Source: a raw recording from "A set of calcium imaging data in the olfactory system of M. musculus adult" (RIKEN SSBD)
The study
In vivo two-photon GCaMP imaging at several levels of the adult mouse olfactory system, comparing activity during nasal airflow (natural breathing, artificial sniffing or continuous flow) and during odors at several dilutions.

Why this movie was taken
It is one trial of a concentration series that includes valeraldehyde, benzaldehyde and blank trials. The mouse is tracheotomized, with artificial sniffing at one cycle per 0.6 s (inferred). GCaMP3 (brighter when calcium rises) is in mitral/tufted cells of the olfactory bulb, probably their dendrites in glomeruli (inferred). The odor, valeraldehyde 1:100, is read from the file label. Stimulus times were not recorded; onset near 55 s is inferred from sampled trials of the series, and odor offset is unknown. Both panels show the same 509 x 24 µm strip. Top, gray: fluorescence, lightly smoothed. Bottom: dF/F against the mean of 48-53 s, blurred by 4 µm (black no change; red, yellow, white increasing; blue, cyan decreasing). Frames are 0.106 s apart, each the mean of 3 scans, covering 48.0-69.8 s of a 73 s recording. Motion and bleaching are uncorrected; detector offset is not subtracted.

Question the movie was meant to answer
Does calcium signal change along the strip during the trial and, if so, where, when, in which direction, and with any relation to the sniff cycle?

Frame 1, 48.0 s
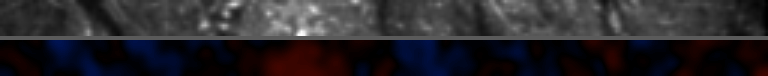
Mitral and tufted cells, the output neurons of the olfactory bulb, are at or near rest here, with only small calcium differences along the strip. Each usually sends its apical dendrite into one glomerulus, where axons of olfactory sensory neurons sharing one receptor type release glutamate onto it. The dendritic tuft depolarizes, calcium enters through voltage-gated channels and NMDA receptors, and GCaMP3 brightens; local interneurons, unlabelled here, shape and can suppress that response.

The strip probably crosses several glomeruli. Its brightest textured patch, roughly 70 µm wide, fits one tuft-filled glomerulus, though resting brightness also depends on GCaMP3 expression and focal depth. The dark oblique bands are probably blood vessels or gaps between glomeruli.

Because the trachea is opened, nasal airflow is set by the pump rather than by breathing. In other work, sensory neurons respond to airflow pressure as well as odorants, so sniffing alone could drive rhythmic input. Valeraldehyde should then recruit glomeruli whose receptors bind it.

The bright patch now sits slightly above its own baseline mean while neighbouring areas sit slightly below. This could be sniff-related or spontaneous activity, but one frame inside the baseline window cannot separate either from noise or tissue movement.

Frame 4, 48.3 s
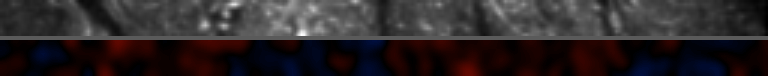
Neighbouring stretches of mitral/tufted dendrite gave brief, opposite fluorescence changes before odor. By 48.1 s the bright tuft patch and the tissue beside it, back to the oblique vessel-like band, rose together over roughly 180 µm. The next 140 µm or so fell below baseline. Both reversed within about 0.2 s, leaving only weak patches at 48.3 s.

The dark bands bound these changes, so they probably follow glomerular territories: airflow-driven excitation in one, and interneuron inhibition or calcium decay after an earlier input in the next. The swings are quick, about 15% within one or two frames, but GCaMP3 can probably follow them. In other work it carries a signal at breathing frequency before odor, and its decay constant is given as about 150 ms from high calcium (PMC4429559). Fine structures dim and brighten in place, roughly in proportion to their surroundings, while the near and far ends of the strip hardly change, so tissue displacement or a focus shift is less likely, though not excluded. One such excursion is shorter than a sniff cycle; repetition every 0.6 s would link it to sniffing.

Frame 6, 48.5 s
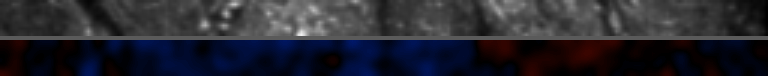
The mitral/tufted dendrites repeat the opposed pattern from before odor, now with its sign reversed. By 48.4 s the bright tuft patch and its near surroundings fall below baseline, while a stretch of roughly 80 µm beyond the second dark band, overlapping the earlier dip, rises. At 48.5 s the rise is weakening and the tuft patch has partly recovered, but a shallow dip now extends across the tissue on both sides of it.

The reversal comes about 0.3 s after the first excursion, half of the inferred sniff cycle. Alternating airflow-driven excitation and inhibition, or glomeruli driven at opposite phases of the sniff, could produce this, but one reversal does not establish a rhythm. The rising stretch ends abruptly, and the far end just beyond it stays at baseline, which suits a glomerular border better than tissue tilting through focus. The tuft's bright spots dull roughly as much as the tissue around them, as a fall in calcium would make them do.

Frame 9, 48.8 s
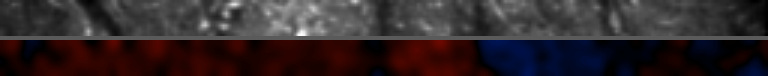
The mitral/tufted dendrites return to the first pre-odor pattern. By 48.6 s the bright tuft patch and its surroundings rise while roughly 140 µm beyond the neighbouring dark band falls. That is 0.5-0.6 s after the earlier matching excursion, so sniff-linked drive becomes more plausible, though two cycles are thin evidence and pump pressure could move tissue at the same interval.

The territories do not change together. At 48.7 s the rise spreads away from the dark band and the dip deepens in the far stretch. By 48.8 s both weaken, while the tissue between the two dark bands has gone from dip to rise, about 0.2 s behind the tuft patch. In other work, airflow alone drives about half of glomeruli, by amounts that differ between them (PMC13116878). Glomeruli driven at different sniff phases would fit these delays and abrupt borders, which a smooth tilt of the tissue would not readily produce. The far stretch's fine texture fades and returns in place with its dip, as expected if calcium is falling and rising in those dendrites.

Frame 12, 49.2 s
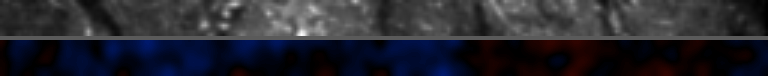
The mitral/tufted dendrites reverse sign again before odor, and the tissue between the two dark bands again follows the tuft patch late. By 49.0 s the tuft patch has fallen below baseline, while the stretch beyond the second band, roughly 80 µm long, has switched from dip to rise. The tuft dip deepens at 49.1 s, stopping abruptly at the first dark band, then largely recovers by 49.2 s, just as the tissue between the bands dips.

This fall comes 0.6-0.7 s after the last one, so both halves of the alternation have now repeated near the inferred sniff period. The repeated lag of 0.1-0.2 s fits glomeruli driven at different sniff phases, with the dark bands as borders. The tuft's recovery within one frame is a rise, so GCaMP3's slow dimming does not limit it, and a new burst of airflow-driven input would explain it. Pump-locked tissue displacement could share this period, but it would have to move each territory with its own delay while leaving the far end still.

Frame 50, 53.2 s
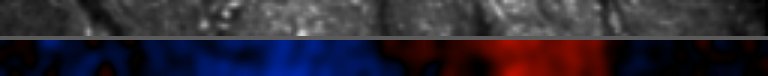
The mitral/tufted cells keep the same alternating pattern about four seconds later, with no lasting rise or fall before the inferred odor onset. The bright tuft patch dips near 52.0, 52.7 and 53.2 s and peaks near 52.3 and 52.9 s, while the roughly 80 µm stretch beyond the second dark band does the opposite. The tissue between the bands still rises 0.1-0.2 s after each tuft peak.

The period is 0.60 s and each swing is about 15% either way, which makes the rhythm convincing and fits glomeruli driven at different phases of artificial sniffing. Chest breathing through the tracheal opening or pump pressure could share this period and move the brain, but the evidence is against movement as the main cause. The tuft's bright spots dim and recover in place, growing sharper rather than blurred as they brighten, and the far end in the same plane shows almost no rhythm. In a blank trial of the same strip the far end swings strongly and the stretch beyond the second band only weakly. Simple pump-locked motion should affect the same tissue each time.

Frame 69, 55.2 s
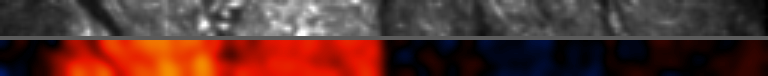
Mitral and tufted cells over about 210 µm now take up calcium, probably as the first sniff carries valeraldehyde to their glomeruli. Until 54.9 s they kept the weak sniff-period alternation, with tuft peaks near 54.1 and 54.8 s. At 55.1 s the tuft patch was still near baseline; by 55.2 s both it and the tissue on either side of the oblique vessel-like band rise far above any earlier peak.

The strongest rise lies in the dimmer tissue beside that band, not in the tuft patch, so resting brightness did not predict it. The two levels meet at the cluster of bright spots, suggesting at least two glomeruli. The response stops sharply at the first dark band, supporting a glomerular border; cells beyond it stay near baseline.

Fine structures brighten in place without a matching opposite dip, favouring calcium entry over movement. The onset falls on the tuft's usual rising phase, fitting sniff-gated delivery, though one frame cannot establish the link.

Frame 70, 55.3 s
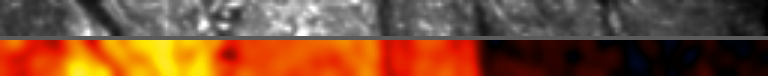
Mitral and tufted cells between the two dark bands now join the response, so their silence a frame ago was a delay rather than a failure to respond. Over roughly 65 µm they go from baseline to a strong calcium rise within 0.1 s, and their fine structures brighten in place. The tissue at the near end of the strip, beyond the oblique vessel-like band, also switches on, while the first responders keep climbing and the dim tissue beside that band stays strongest.

The lag matches the 0.1-0.2 s by which this territory trailed the tuft patch before odor. Its glomerulus may therefore keep a later sniff phase, set by when its sensory neurons are reached or how quickly they fire, although excitation relayed from neighbouring glomeruli is possible. The whole territory rises together and stops abruptly at the second band, which favours separate glomeruli over a spreading wave. Cells beyond that band change no more than they did before odor.

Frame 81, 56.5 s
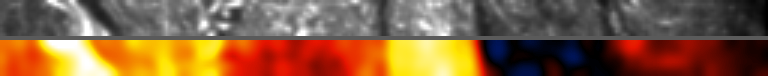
Mitral and tufted cells beyond the second dark band and at the far end were late rather than unresponsive, and their bursts of calcium are brief. Between 55.3 and 55.5 s these remaining territories switch on, with dendrites brightening in place, and both roughly double their signal by 55.6 s. The stretch just beyond the band fades by 56.0 s and is at or slightly below baseline by 56.5 s; the far end falls to less than half its peak by 56.0 s and to about 30% above rest by 56.5 s. The first stretch's delay of 0.2-0.3 s after the tuft patch fits its opposite sniff phase before odor. No comparable second rise is seen near its next expected peak, about 56.3 s, so interneuron inhibition recruited by neighbouring glomeruli, or weaker sensory input, probably curtails the response. The final dip is too small to prove suppression.

Other territories stay active. Tissue between the bands peaks near 55.8-55.9 s, sags at 56.3 s and climbs again by 56.5 s, suggesting a fresh sniff adding to sustained calcium. The near end, the strongest responder, falls after 55.8 s, yet dendrites lining the oblique vessel-like band remain intense, so cells there may belong to different glomeruli. The tuft patch holds a moderate response.

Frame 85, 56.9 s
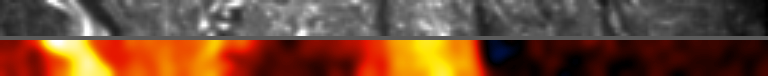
The mitral/tufted response is now waning, but each territory relaxes on its own schedule, with the sniff-period rhythm apparently riding on the decline. The tuft patch loses calcium signal steadily from 56.5 s, comes close to baseline at 56.8 s and edges up at 56.9 s. That low falls where its pre-odor rhythm predicts one, though a single-frame upturn is weak evidence of new input. Tissue between the bands holds its high level until 56.7 s and only then sags, keeping its lag of 0.1-0.2 s or so.

Beyond the second band, cells dip below baseline throughout their roughly 80 µm territory at 56.6-56.7 s, then largely recover by 56.9 s. This dip fits interneuron inhibition, but it is no deeper than the dips there before odor, so it may be only the low point of the sniff rhythm; one cycle cannot show whether the cells are being held down. It now falls together with the tuft patch's low rather than opposite to it, a first sign that odor has shifted this territory's sniff phase.

Dendrites lining the vessel-like band remain strongest while the near end fades, perhaps reflecting stronger or longer-lasting receptor input.

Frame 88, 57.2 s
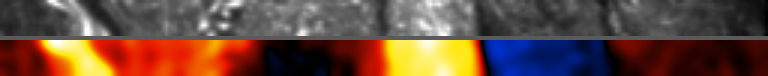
Mitral/tufted cells between the two dark bands receive a fresh burst of excitation while their neighbours beyond the second band are probably being suppressed. The between-band dendrites brighten in place by 57.0 s and stay high, about 0.5-0.6 s after their previous climb, which strengthens the idea that each sniff renews input on top of retained calcium.

Beyond the second band, the dip starts patchily at 57.0 s and fills the roughly 80 µm territory by 57.2 s, about 0.5-0.6 s after the last dip and visibly deeper. Its oblique dendrites dim in place, and the dip ends sharply at both borders. Periglomerular or short-axon cells driven by active glomeruli could reduce firing and calcium here.

The tuft patch also slips close to baseline, about one sniff period after its last low, so its upturn at 56.9 s fits a small sniff-paced peak on a falling level. The two territories now rise and fall together, whereas before odor they alternated. Odor has probably retimed the cells beyond the second band, through earlier sensory input or through inhibition that arrives at a fixed point in the sniff. Dendrites along the vessel-like band stay strongly active.

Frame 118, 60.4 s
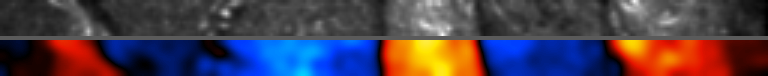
The mitral/tufted population has shifted to a different activity pattern, with early responders suppressed, one territory still excited and another recruited a second time. The bright tuft patch crosses baseline near 57.6 s and sinks about 45% below it. Its fine structures dim but remain in place, and its sniff-paced swings shrink from about 15% to 2-3%. Movement locked to the pump would be expected to persist, so the loss points to reduced neural drive. In a blank trial of the same strip the tuft patch fell as far from about 55 s, so its suppression need not come from valeraldehyde; loss of tonic sensory input when the air supply changes is as likely as interneuron inhibition. Blocking nasal airflow lowers resting glomerular calcium in other work (PMC13116878).

The stretch beyond the second dark band also stays low, dipping 20-30% below baseline, but did not fall in the blank. Interneurons driven by active glomeruli probably hold it down. Bleaching alone cannot explain neighbours that brighten.

Cells between the bands remain strongly active. At the far end, dendrites over roughly 70 µm brighten in place from about 57.5 s to roughly twice rest, perhaps through slow receptor recruitment or release from inhibition. Both territories peak near 59.5 and 60.1 s, consistent with sniff-paced input on sustained calcium. The vessel-lining dendrites keep only a modest response, while the dim tissue beside them has fallen to or below baseline.

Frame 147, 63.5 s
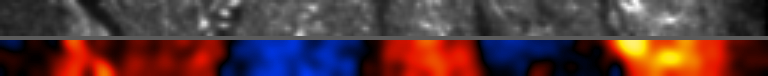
Mitral and tufted cells change together at about 61.4 s, probably because odor delivery ends. Cells between the bands drop from about 140% above rest at 61.2 s to about 45% at 61.8 s. Far-end cells instead skip their next trough and climb to their maximum near 62.2 s. Blank and benzaldehyde trials of the same strip also shift at about 61.3-61.5 s, which supports a common switch in the air stream.

Sniff-paced peaks then resume at new levels. Between the bands they reach only about 100% at 62.5 and 63.0-63.1 s, against about 160% before the switch, so these cells have lost part of their drive. The dim tissue beside the oblique vessel-like band, still below baseline at 61.6 s, rises to 25-30% above it at its peaks, and the lining dendrites stay raised. The tuft patch recovers from about 45% to 20-25% below baseline by 63.5 s and regains its rhythm. Cells beyond the second dark band dip less, reaching baseline in parts near 62.7-62.8 and 63.3 s. Inhibition is probably easing and airflow-driven input returning.

Far-end and between-band cells peaked almost together before the switch; now the far end is strongest near 62.7-62.8 and 63.3-63.5 s, when those cells weaken. Removing odor has apparently retimed one glomerulus against another, which a fixed pump-locked movement would not do.

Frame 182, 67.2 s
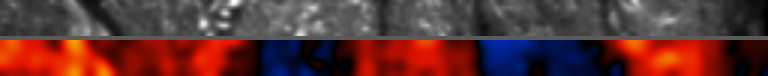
Mitral and tufted cells at the near end of the strip have become active again, while the far end and the cells between the bands are waning. The near-end dendrites stay close to baseline until about 65.0 s, then remain above it, climbing with each sniff to peaks near 66.4 and 67.0 s. The far end peaks at about the same times and was also near its peak at 63.5 s, so sniff phase does not explain the near-end rise. Far-end peaks are now weaker than at 63.5 s.

The near end responded early to odor and then faded, and this second phase begins about 3.5 s after the probable end of odor delivery. It may reflect release from inhibition, returning sensory drive or a delayed odor-off response. In a blank trial the near end showed no such late climb, so prior odor seems to matter. Slow depth drift could lift so dim a region but would not by itself give it a strong sniff rhythm.

The tuft patch is still below baseline, but its dip has shrunk, and its edge at the first dark band now rises above baseline in part of each cycle, which supports easing suppression. Cells between the bands remain excited, peaking near 66.1 and 66.7 s, but at about half their level at 63 s. Beyond the second band, cells still dip with each sniff, so recovery is uneven.

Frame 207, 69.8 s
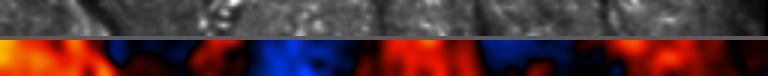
Mitral and tufted cells end the movie in a split state, with some territories excited, some near or below baseline, and the sniff-period rhythm still riding on both. Near-end dendrites climb further: their peaks near 68.7 and 69.4-69.5 s stand about 160% above rest, well above their level at 67.2 s, favouring renewed sensory drive or release from inhibition over a brief fluctuation. Far-end peaks slip a little lower, so that territory is still waning slowly.

The tuft patch reaches baseline near 68.8 and 69.5 s but dips again by 69.2 and 69.8 s, so its recovery is incomplete. Cells between the bands now peak about 0.3 s after each tuft peak, later than the 0.2 s seen before odor, and more weakly. The sniff period has persisted, but the phase of each glomerulus has not stayed fixed: the stretch beyond the second band, opposite to the tuft before odor, now peaks only about 0.15 s ahead of it. Such territory-specific retiming is hard to explain by one pump-locked movement and probably reflects a lasting change in the balance of sensory drive and inhibition after odor, although slow depth drift may contribute to the levels.

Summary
Mitral and tufted cells receive sensory-neuron glutamate in glomeruli, while local interneurons can restrain them. Sniffing delivers odor in pulses, so calcium can carry both a fast rhythm and a slower odor response. Before odor (48-55 s), neighbouring territories alternated by about 15% every 0.60 s, while the two ends were nearly still. At 55.2 s roughly 210 µm of tissue switched on, probably as valeraldehyde arrived; cells between the dark bands followed at 55.3 s and the remainder by 55.5 s. By 57.2 s the territories had diverged. The far end burst at about 55.6 s, fell almost to baseline near 57 s and rose again. At 60.4 s the tuft patch and the cells beyond the second band lay below baseline, while cells between the bands stayed excited. A second joint change came at about 61.4 s, probably the end of odor: between-band cells lost more than half their signal within 0.6 s, the far end rose to its maximum near 62.2 s before declining slowly, and the suppressed territories began to recover. Near-end cells reactivated from 65 s. At 69.8 s excitation and suppression still coexisted.

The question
Yes: calcium signal clearly changes, and the change differs by territory. Nearly all territories rise at 55.2-55.5 s. By 60.4 s some are excited and others below baseline, and 69.8 s shows incomplete recovery with near-end reactivation. Changes repeat at the inferred 0.6 s sniff period before, during and after the response. Movement is unlikely to be the main cause of that rhythm: fine structures brighten in place without blurring, neighbouring tissue in the same plane can be still, the tuft patch's rhythm nearly vanished while it was suppressed, and territories changed phase separately. The sniff link remains indirect because no sniff trace was recorded. Stimulus timing is inferred too, although blank and benzaldehyde trials of the same strip also shift near 55 and 61.3-61.5 s, so activity after that is probably post-odor.

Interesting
1. The far end responds twice, with a near-baseline trough around 57 s. Early excitation may be cut by interneurons, then return through release or slower receptor input. The sequence is clear in this trial; the cause is a guess. Repeat with recorded odor timing, image sensory-axon calcium, and block GABA receptors locally.

2. The tuft patch and the cells beyond the second band switch from early excitation to suppression, but perhaps for different reasons. In a blank trial the tuft patch fell as far, so its suppression need not come from valeraldehyde and may reflect lost tonic input when the air stream changes. The cells beyond the second band did not fall in the blank, so odor-driven inhibition is likelier there and could sharpen contrast between glomeruli. I am moderately confident. Test with repeated blanks, an unswitched air stream, a calcium-insensitive reference fluorophore and interneuron silencing.

3. Odor changes when in the sniff a glomerulus is active. Cells beyond the second band alternated with the tuft patch before odor, moved into phase with it during odor, and only partly moved back afterwards. Cells between the bands kept a lag near 0.2 s until it lengthened to about 0.3 s by the end. The shifts are well measured in this trial; whether sensory input or inhibition causes them is open. Record pump pressure, vary sniff rate, stop nasal flow while the animal still breathes, and image sensory axons and output cells together.

